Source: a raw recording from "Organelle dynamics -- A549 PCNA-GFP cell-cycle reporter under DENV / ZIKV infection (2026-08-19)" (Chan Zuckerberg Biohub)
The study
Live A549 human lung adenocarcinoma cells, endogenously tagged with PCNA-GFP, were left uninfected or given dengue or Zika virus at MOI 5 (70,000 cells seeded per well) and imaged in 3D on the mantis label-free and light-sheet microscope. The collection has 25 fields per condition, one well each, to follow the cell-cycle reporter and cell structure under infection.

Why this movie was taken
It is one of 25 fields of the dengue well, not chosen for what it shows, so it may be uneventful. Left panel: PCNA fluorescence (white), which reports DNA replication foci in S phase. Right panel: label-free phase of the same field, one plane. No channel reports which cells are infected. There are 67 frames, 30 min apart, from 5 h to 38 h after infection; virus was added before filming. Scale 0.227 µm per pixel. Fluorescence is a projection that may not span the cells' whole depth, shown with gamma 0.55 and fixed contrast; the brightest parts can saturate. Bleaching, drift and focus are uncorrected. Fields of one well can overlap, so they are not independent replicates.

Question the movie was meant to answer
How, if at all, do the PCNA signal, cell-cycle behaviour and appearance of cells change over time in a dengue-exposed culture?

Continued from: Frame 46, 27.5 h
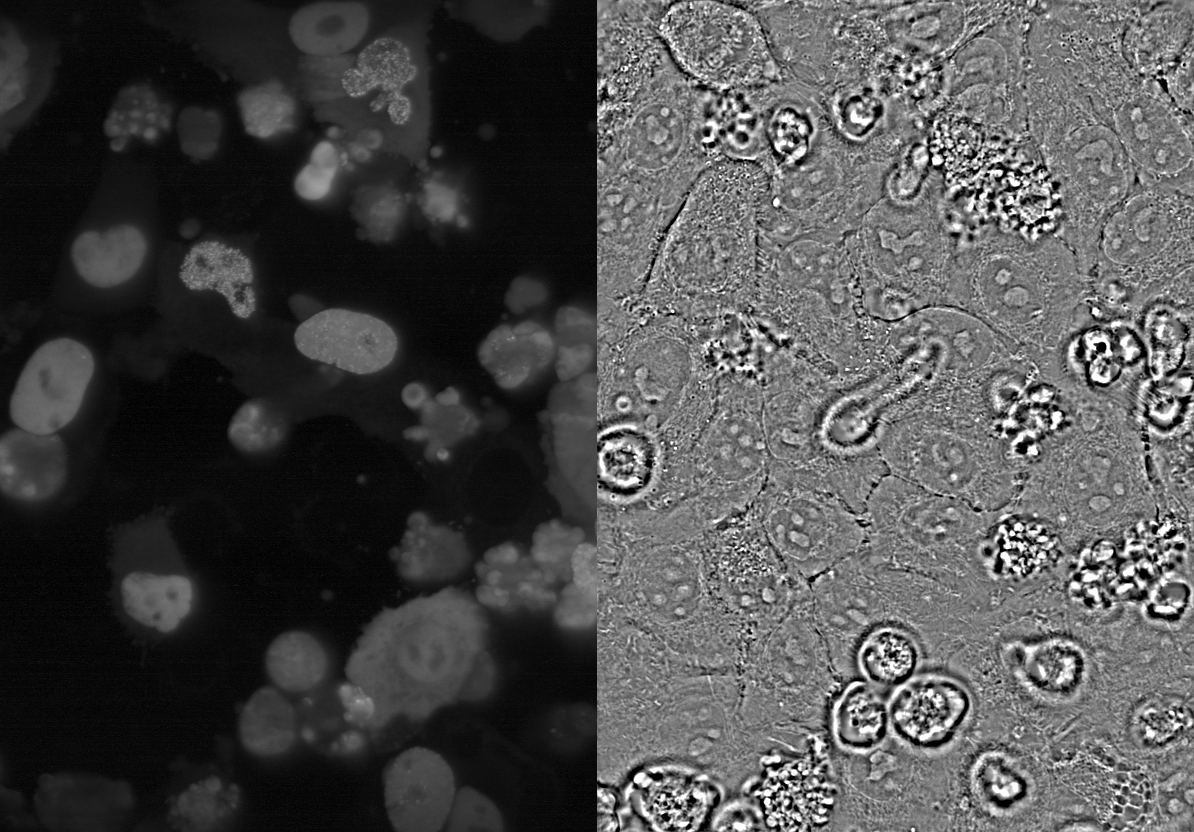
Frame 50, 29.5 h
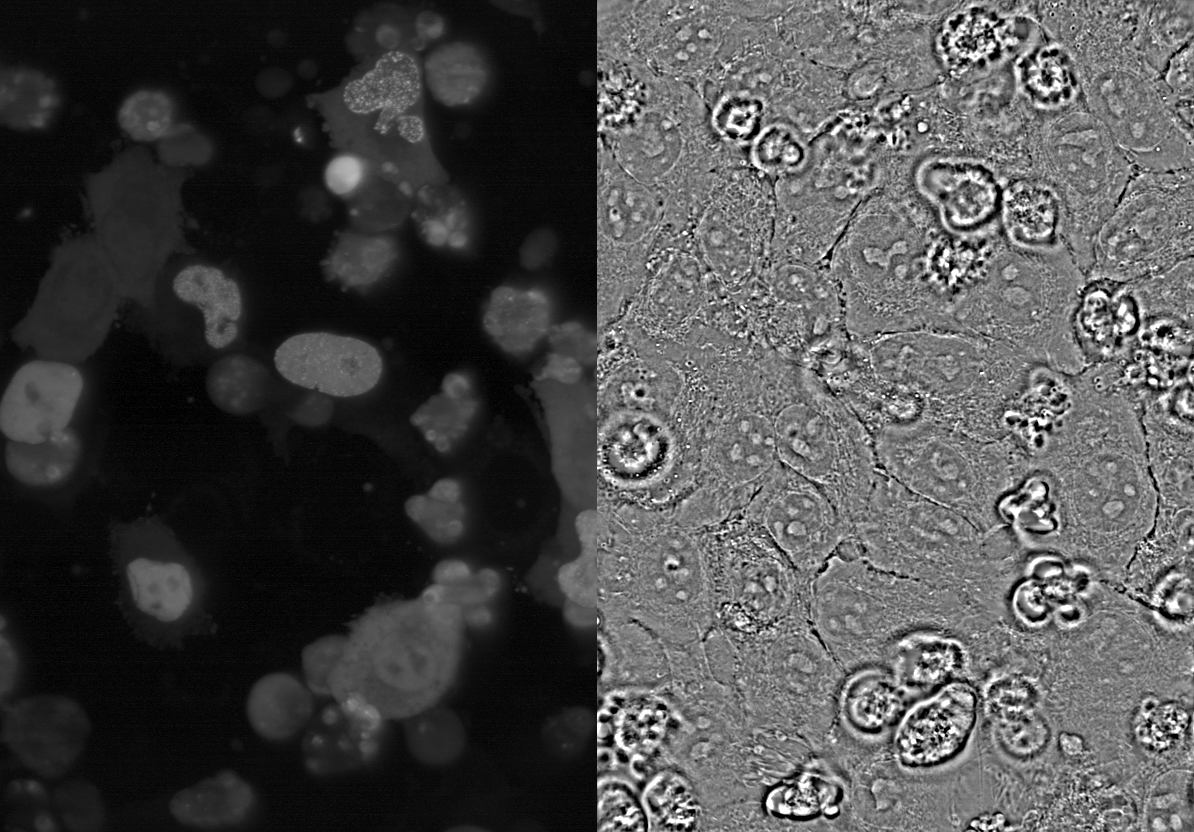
Mitosis continues amid the deaths. The upper-left cell with an even, heart-shaped nucleus disperses its PCNA by 28 h while phase shows a smooth ball. By 28.5 h it has elongated into a spreading pair, and two flat daughters are distinct by 29.5 h. This nucleus entered S phase at about 7.5 h and lost its last dots by 22.5 h, so S phase took about 15 h and G2 about 5 h. That G2 is longer than the 1 to 2.5 h of earlier cells here, but lies within the 5 to 7 h of several uninfected cells. The daughters' PCNA is still nearly cell-wide at 29.5 h, so nuclear re-import seems slow.

The lobed left-central nucleus survives as its clumps fade to weak, finer speckles. Advancing replication should coarsen foci, so this fading looks more like replication or repair winding down unfinished. The ragged nucleus and its small satellite both keep foci, so even the satellite holds loaded PCNA.

The top oval nucleus vanishes by 28 h as a blebbed cluster appears beside it, probably another death. Right-hand corpses merge many small blebs into fewer swollen ones, as in secondary necrosis. The stretched central corpse recoils and loses phase contrast, through lysis, detachment or perhaps neighbour engulfment.

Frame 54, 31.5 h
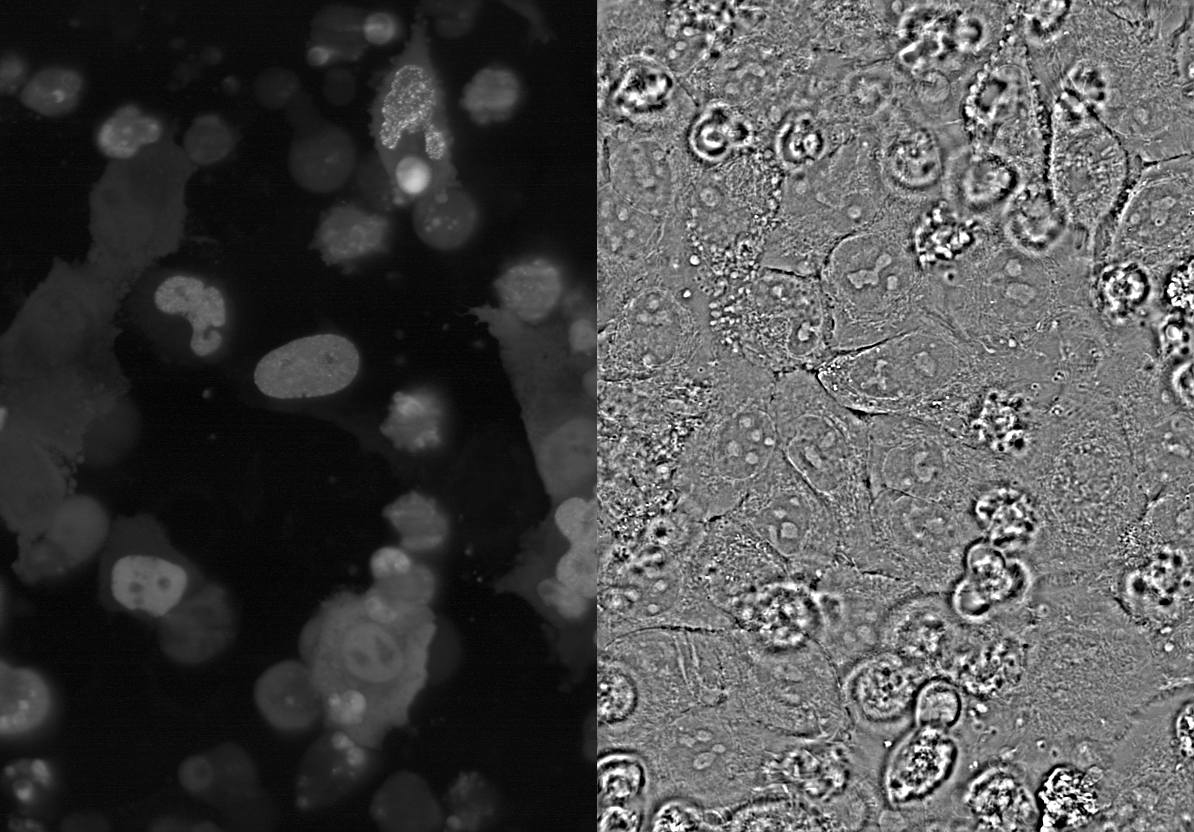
Mitosis continues among the dying cells. The left-edge cell keeps a bright, even nucleus until 30 h, then spreads its PCNA through a retracted cell by 30.5 h, as when the envelope breaks down. By 31 h it has probably split into two granular bodies, and these flatten by 31.5 h. It had lost its last S-phase foci by about 20.5 to 21 h, so it spent nearly 10 h in G2, far longer than early cells here; delay, by any stress, is possible, but the cell was not arrested. At 31.5 h an unlabelled upper-right cell also has a metaphase-like plate. The pair born nearby at about 28.5 h still holds dim, cell-wide PCNA three hours on, whereas earlier daughters gathered it into nuclei within about an hour. Weak import or a low-PCNA G1 could explain this; neither is specific to dengue.

The ragged-nucleus cell pulls in to a narrow spindle by 31.5 h, its nucleus elongating while the foci persist and look coarser. Retraction could precede division or death, but the loaded PCNA argues against mitosis yet.

The rounded central corpse leaves the oval nucleus by 30.5 h, as a similar dotted sphere appears near the upper corpses, so it probably detached and drifted. The oval and lobed left-central nuclei survive, both now only faintly textured.

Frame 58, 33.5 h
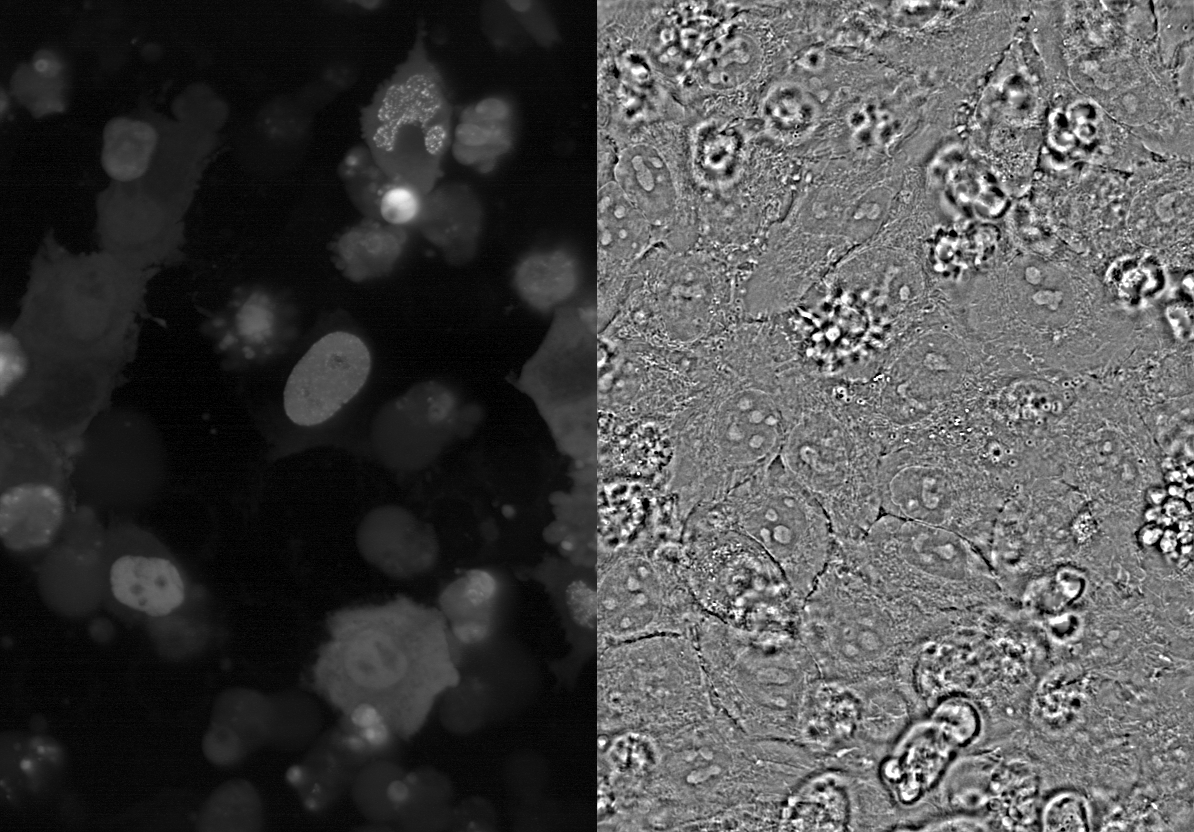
The lobed left-central cell now dies like its neighbours, while cells without detectable PCNA-GFP keep dividing. Its nucleus is curved and weakly textured at 32 h, then shrinks and smooths by 32.5 h as the cell blebs; by 33 h it is a bright clump amid fragments. Its foci had already faded over the preceding hours without a late-S stage, so this is another unfinished-looking S phase followed by apoptosis-like death. The lobed right-edge cell also becomes a granular cluster by about 33 h.

At 32 h, two neighbouring unlabelled cells at right are retracted on fibres with chromosomes gathered in plates, and both sites are flat again by 32.5 to 33 h. A third, with a plate at 31.5 h, is two retracted cells by 32 h. Division is thus not blocked across the culture.

Older corpses ruffled at 31.5 h turn smooth, swollen and dimmer: one near the oval nucleus by 32 h, another below by 33.5 h. Swelling with dimming supports secondary necrosis, with PCNA probably leaking through failing membranes.

The oval nucleus survives and rotates, its faint texture unchanged for about 11 h, so it is neither progressing to late S nor dividing. The ragged nucleus keeps its foci. The upper-left daughters still show mostly cell-wide PCNA five hours after division. Which cells are infected remains unknown.

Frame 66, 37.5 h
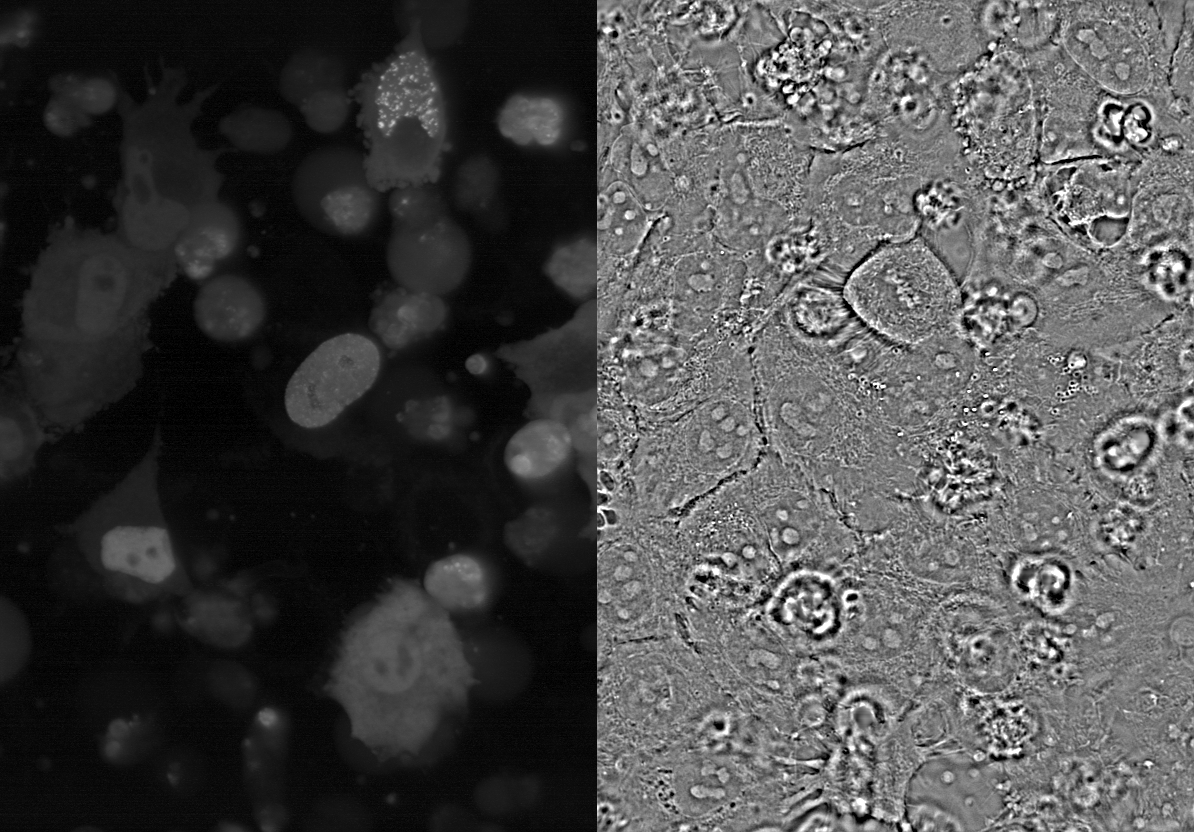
The older corpses keep failing, and death now also takes cells without detectable PCNA-GFP. One such cell is flat with clear nucleoli at 36 h and a mass of blebs by 36.5 h; another granular cluster with no matching PCNA appears at the top by 37.5 h. Below the ragged-nucleus cell, a compact bright body dims by 35 h as PCNA fills a round sac, which is even by 37 h. The granular central corpse also rounds into a smooth sphere by 36 h. Both fit secondary necrosis, with PCNA escaping condensed nuclear remnants.

Proliferation persists in another unlabelled cell: flat at 37 h, it is retracted on fibres by 37.5 h with its chromosomes probably gathered in a plate.

The ragged nucleus's foci become fewer and brighter, as in late S. Its PCNA has been loaded for some 20 h, but a nucleus in an uninfected field stays speckled for about 25 h before a normal exit, so a slow S phase is as likely as stalled forks or repair. The oval nucleus keeps its faint texture, and the lower-left one stays even. The upper-left daughters still hold PCNA cell-wide nine hours after division, a state already present in other cells at 5 h. These survivors reveal no infection-specific change.

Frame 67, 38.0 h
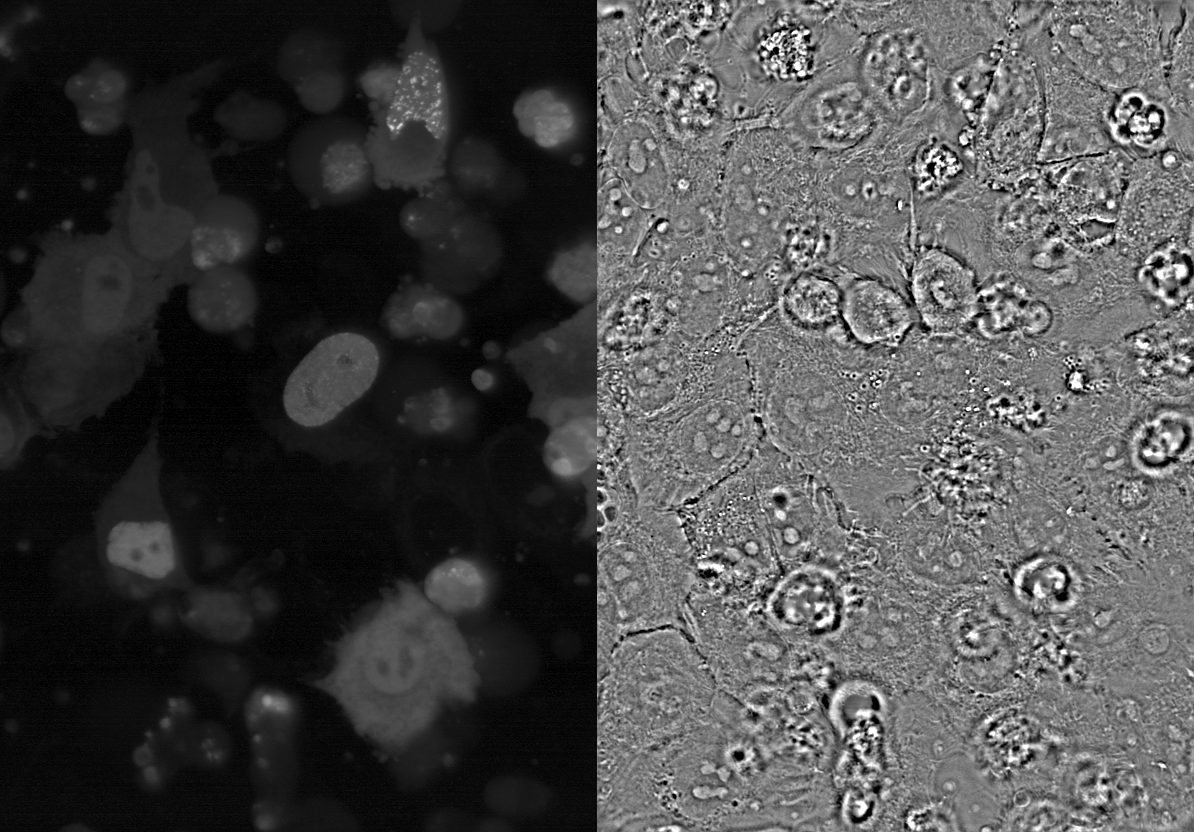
The retracted cell without detectable PCNA-GFP completes mitosis: the flat cell of 37 h is now two rounded bodies side by side, one still tethered by a thin fibre. This confirms the metaphase plate reading and puts chromosome separation and cell splitting within about half an hour, so even at 38 h some cells in this dengue-exposed well can divide.

The labelled survivors barely change. The ragged nucleus keeps its bright, coarse foci without dividing or collapsing, compatible with a slow late S or with stalled replication. The oval nucleus stays faintly textured, the lower-left one even, and the upper-left daughters still hold PCNA cell-wide. At the top, the unlabelled cell that was blebbing at 37.5 h has compacted into a small granular corpse, now clear of an older, dim, PCNA-filled oval body it had overlapped.

The movie thus shows early cycling, S phases that increasingly fade before a late stage, and deaths from about 18 h, mostly in labelled cells. Uninfected fields filmed the same way show few deaths, so imaging alone does not explain them. Without an infection marker, and with one well per condition, dengue is a plausible but unproven cause.

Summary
PCNA clamps gather on replicating DNA, so S-phase nuclei are speckled. Foci normally coarsen as later domains replicate, and clamps then unload into an even nucleoplasm. Mitosis spreads PCNA through the cell until new nuclei re-import it.

From 5 to about 17 h, cells entered S phase, finished it and divided asynchronously. Origins fired within one or two frames, final foci cleared in 0.5 to 1.5 h, and several cells rounded 1 to 2.5 h later. Many nuclei were already lobed, and some of these cells divided.

From 15.5 h, a growing number of nuclei lost fine foci without the coarse late-S stage. Blebbed clusters appeared from 17.5 h. The first well-resolved apoptosis-like death followed at 18.5 to 19.5 h, and deaths clustered from 22.5 to 27 h. Condensed nuclei kept PCNA at first; later, many corpses swelled and dimmed, as in secondary necrosis. By 38 h few intact labelled cells remained, while a cell without detectable PCNA-GFP had just divided.

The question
The movie shows a clear change, and comparison fields help interpret it. About ten nuclei are speckled at 5 h and a similar number at 12.5 h; at 38 h one has bright foci and one a faint texture. Labelled cells were lost mainly by death, with no synchronous arrest. Blebbed or rounded material covered under 1% of the field until about 17 h and about 15% near 28 h. It reached about 10% in a second field of this well and 7% in one Zika field, but stayed at or below about 2% in three uninfected fields, where labelled cells mostly survived and cycled. Imaging alone therefore does not explain the loss. Dengue is a plausible cause, and at MOI 5 it is reported to kill some A549 cells [PMC3817122]. This remains an association: infected cells are unmarked, and each condition is one well. Division continued around 28, 31, 32 and 38 h. Lobed nuclei, clumped S-phase starts and cell-wide PCNA also occur without infection, so they are not dengue signs. Bleaching may dim late signals.

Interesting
Seven nuclei followed here faded from speckled to nearly even between about 15 and 30 h without coarsening, and six of them later died, most within 1 to 6 h. Early exits here and nine followed in uninfected fields coarsened strongly before clearing. Speckled neighbours at the same time argue against focus or bleaching. Replication may stall before death; I am fairly sure of the pattern, not of its cause. Test with EdU pulses, γH2AX, RPA and viral antigen staining.

Death falls mostly on labelled cells: at 26 to 29.5 h over 90% of blebbed area overlapped PCNA signal, which covered about 40% of the field. The bias is weaker in the other dengue and Zika fields, and two unlabelled cells here died near 36.5 and 37.5 h. Tagging may sensitise cells to infection, or labelled deaths may be easier to see. Test with untagged infected wells and cleaved caspase-3.

Timing varied widely. Early G2 seemed to last 1 to 2.5 h, but two late cells took about 5 and 10 h; several uninfected cells took about 5 to 7 h. The ragged nucleus held foci from 17 to 38 h, but an uninfected nucleus stayed speckled for about 25 h. A late G2 delay is therefore tentative, and long S phase alone is not abnormal. Test with a CDK1 reporter and many tracked cells per condition.

